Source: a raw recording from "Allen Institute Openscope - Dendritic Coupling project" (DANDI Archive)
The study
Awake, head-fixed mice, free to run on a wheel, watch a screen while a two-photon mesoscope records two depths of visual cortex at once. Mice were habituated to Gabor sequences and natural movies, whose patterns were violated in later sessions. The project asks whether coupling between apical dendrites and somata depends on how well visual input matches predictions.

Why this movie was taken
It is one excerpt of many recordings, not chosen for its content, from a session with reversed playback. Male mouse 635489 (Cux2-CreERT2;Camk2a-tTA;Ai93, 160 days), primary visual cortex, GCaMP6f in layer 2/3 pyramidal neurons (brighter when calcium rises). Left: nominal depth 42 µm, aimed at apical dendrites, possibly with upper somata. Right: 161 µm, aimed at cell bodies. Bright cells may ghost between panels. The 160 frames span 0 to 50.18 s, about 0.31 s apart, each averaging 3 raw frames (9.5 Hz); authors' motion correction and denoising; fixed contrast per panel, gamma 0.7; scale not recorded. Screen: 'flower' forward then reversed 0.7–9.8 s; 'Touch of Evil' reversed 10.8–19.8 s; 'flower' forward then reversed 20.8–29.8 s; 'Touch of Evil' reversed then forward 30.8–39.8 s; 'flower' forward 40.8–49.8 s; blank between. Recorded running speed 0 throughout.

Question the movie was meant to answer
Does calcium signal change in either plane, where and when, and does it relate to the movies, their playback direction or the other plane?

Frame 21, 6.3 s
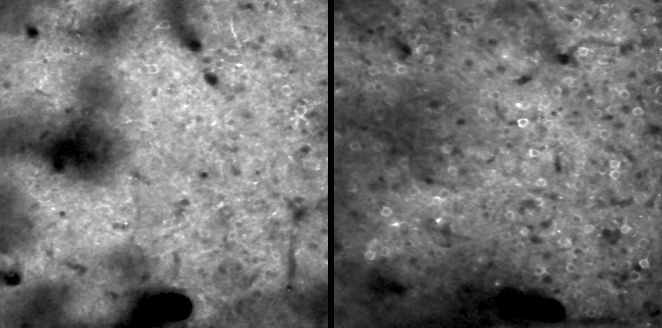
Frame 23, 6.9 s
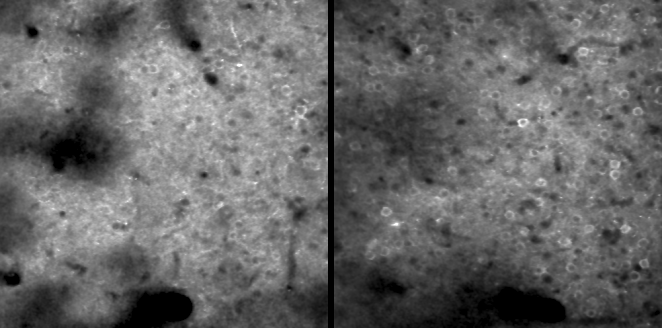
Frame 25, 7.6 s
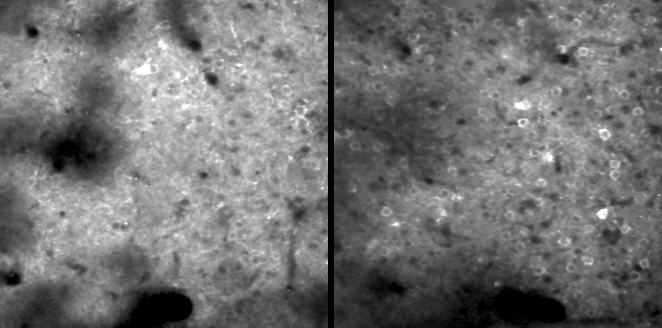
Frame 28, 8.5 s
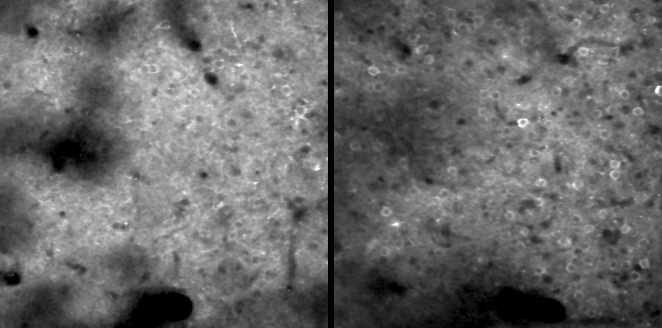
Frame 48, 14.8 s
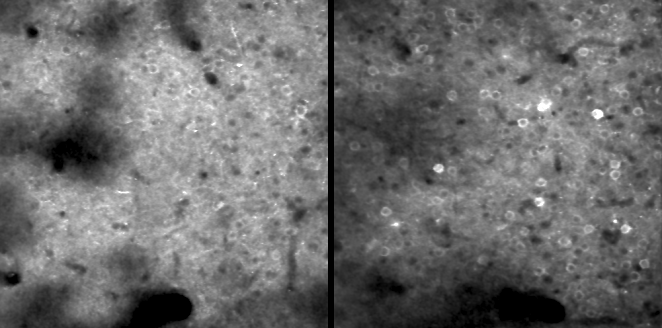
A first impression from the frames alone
One set of shallow and deep dendrites co-activates, but the shallow-to-deep balance tips in opposite directions on different events. Seen: the segments and spots rise together at 2.8–3.2, 39.8–40.1 and 44.2–44.5 s. The segments dominate at 9.8–11.0 s (spots about a fifth of their earlier level, per the notes) and the spots dominate at 49.9–50.2 s. Inference: several spots at 161 µm are hard to explain by one apical trunk in cross-section. They better fit basal or oblique dendrites of a soma lying between the planes, with the shallow segments as its tuft. Apical-weighted and basal-weighted events in one cell would then be visible without seeing the soma, which is the coupling the project asks about. Two highly synchronous neurons remain possible.

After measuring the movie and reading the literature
One neuron's top and lower branches usually co-fire
Upper and lower dendrites that probably belong to one neuron, whose cell body is out of view, brighten together in three recordings on consecutive days; in 2 of 14 smaller events the upper branches clearly brighten more, and the claimed opposite tilt in this movie does not hold up.

Four dendrite segments near the brain surface and about a dozen spots 120 um deeper brighten together. A map seeded on one segment returns 10 deep components, all clustered, and no soma appears in either plane. Main pairs correlate at 0.67-0.92 across planes, though some spots are looser. Positions differ between panels, so crosstalk is not supported. The set co-activates in 3 of 3 clips of this mouse, on three consecutive days. I infer one neuron with its soma out of view, tuft above and basal or oblique branches below, at about 0.75. The arbor is untraced and the radial test failed (p = 0.11).

The claim that the balance tips in opposite directions does not hold in this movie. At 50 s the summed ratio is 0.85-0.94, within error of 1, with one shallow segment joining the few bright spots and most spots silent. The first reader compared selected structures, and the excerpt cuts that event off as it rises.

The shallow-weighted episode is real in the pixels. At frames 35-36 the ratio is 3.6-7 depending on region choice. Frame 33 is not robust after dropping contaminated regions. Across 14 non-reference events in three clips, 2 are shallow-weighted under both treatments: this one and frame 80 on day 159. Two day-159 events lean deep only before contaminated regions are dropped. Still, between frame 80 and those events shallow signal falls while deep rises, which one fixed indicator curve cannot produce. Residual variation follows branches rather than planes (p = 0.13), and one segment fires alone at frames 72-74.

Could processing have made this? There is no projection. Three-frame averaging treats both planes alike and hides timing, not a several-fold ratio. Clipping affects large events in the main movie, but at most 3% of a region on day 159. The authors' denoising, shrinking and depth drift cannot be excluded; at frame 36 image similarity is in the lowest 10-11% in both planes. The excerpt is 480 of 37,409 raw frames, so event statistics are thin.

Nearest opened paper: PMC6821494, mostly global events with rare independent branch activity in L2/3; PMC6974354 finds soma-to-tuft loss in V1 L5. What is left as new is a tuft-weighted bias in 2 of 14 events of one putative V1 L2/3 neuron. Cause, mechanism and any relation to the movies or playback direction are untested. Tracing, z-checks and full-session raw data would decide.

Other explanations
1. Two or more highly synchronous neurons, about 0.2. For: no tracing; two and three NMF components raise fit from 0.77 to 0.83 and 0.88. Against: 3 of 3 same-mouse clips, 10/10 clustered spots.
2. Overlapping processes in dense labelling. For: segment (136,208) fires alone at 72-74 and its counterpart on day 159, (138,228), is highest of the segments at frames 16, 80, 120; spots (171,195) and (191,236) have own events. Dropping such regions makes frame 33 and both deep-weighted events non-significant. Against: frames 36 and 80 survive dropping. Likely a part-cause.
3. Small axial movement. For: z not measured; at frame 36 image similarity to the median is in the lowest 10-11% of frames in both planes, which also happens when cells fire. Against: day-159 frame 80 is at the 42nd and 90th percentile; lateral shift at most 0.1 px. About 0.15.
4. Indicator nonlinearity, clipping, denoising. Could inflate main-movie ratios; nonlinearity and clipping cannot explain the day-159 reversal. Authors' denoising cannot be excluded without raw data.
5. Crosstalk: not supported, positions do not coincide.
6. Branch-specific rather than apical/basal bias: at least as good for most residual variation and for the 50 s event.

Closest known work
Nearest: PMC6821494 (opened, passages), mouse motor cortex L2/3 with soma plus dendrite and L5 tuft, GCaMP6f. Same: most dendritic transients coincide with global events, low rates of independent branch activity, local amplitude modulation during global events left open. Differs: area, task, soma recorded and dendrite followed. Left as new: only several-fold event-to-event change in tuft against lower-branch amplitude in one putative V1 cell.
PMC6974354 (opened, passages): V1 L5, two-plane GCaMP6s. Same: strong coupling, compartment-specific events mainly small; warns that overlapping dendrites, movement and indicator affinity mimic local events. Differs: attenuation runs soma to tuft, opposite to the two shallow-weighted events here.
PMC9233502 (opened, passages): anaesthetised auditory cortex L2/3, learning enhances tuft but not basal responses; occasional events confined to one tuft branch.
PMC6879601 (search abstract only): V1 L2/3 tuning robust to tuft removal.
Smith et al. 2013, local apical events in V1 L2/3, known only through PMC10860604; not opened.

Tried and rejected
- Opposite tilt at 49.9-50.2 s: rejected for the plane.
- Deep-weighted events on day 159 (101, 115): 0.60 (0.41-0.87) and 0.66 (0.46-0.94) with all regions, but 0.82 with intervals spanning 1 after dropping; not kept.
- Frame 33 as a separate robust event: not kept.
- Radial alignment of spots: p = 0.11.
- Plane as main residual axis: p = 0.13-0.15.
- Soma search in both planes: none found.
- Automatic cross-plane search: 2-5 candidates per movie. Five seeds mapped: main set as positive control; rec_15984158 and rec_15985024 look like cells with a deep soma; rec_15985553 is neuropil around a bright cell; rec_15985577 is scattered.
- Stimulus or direction dependence: not testable with so few events.

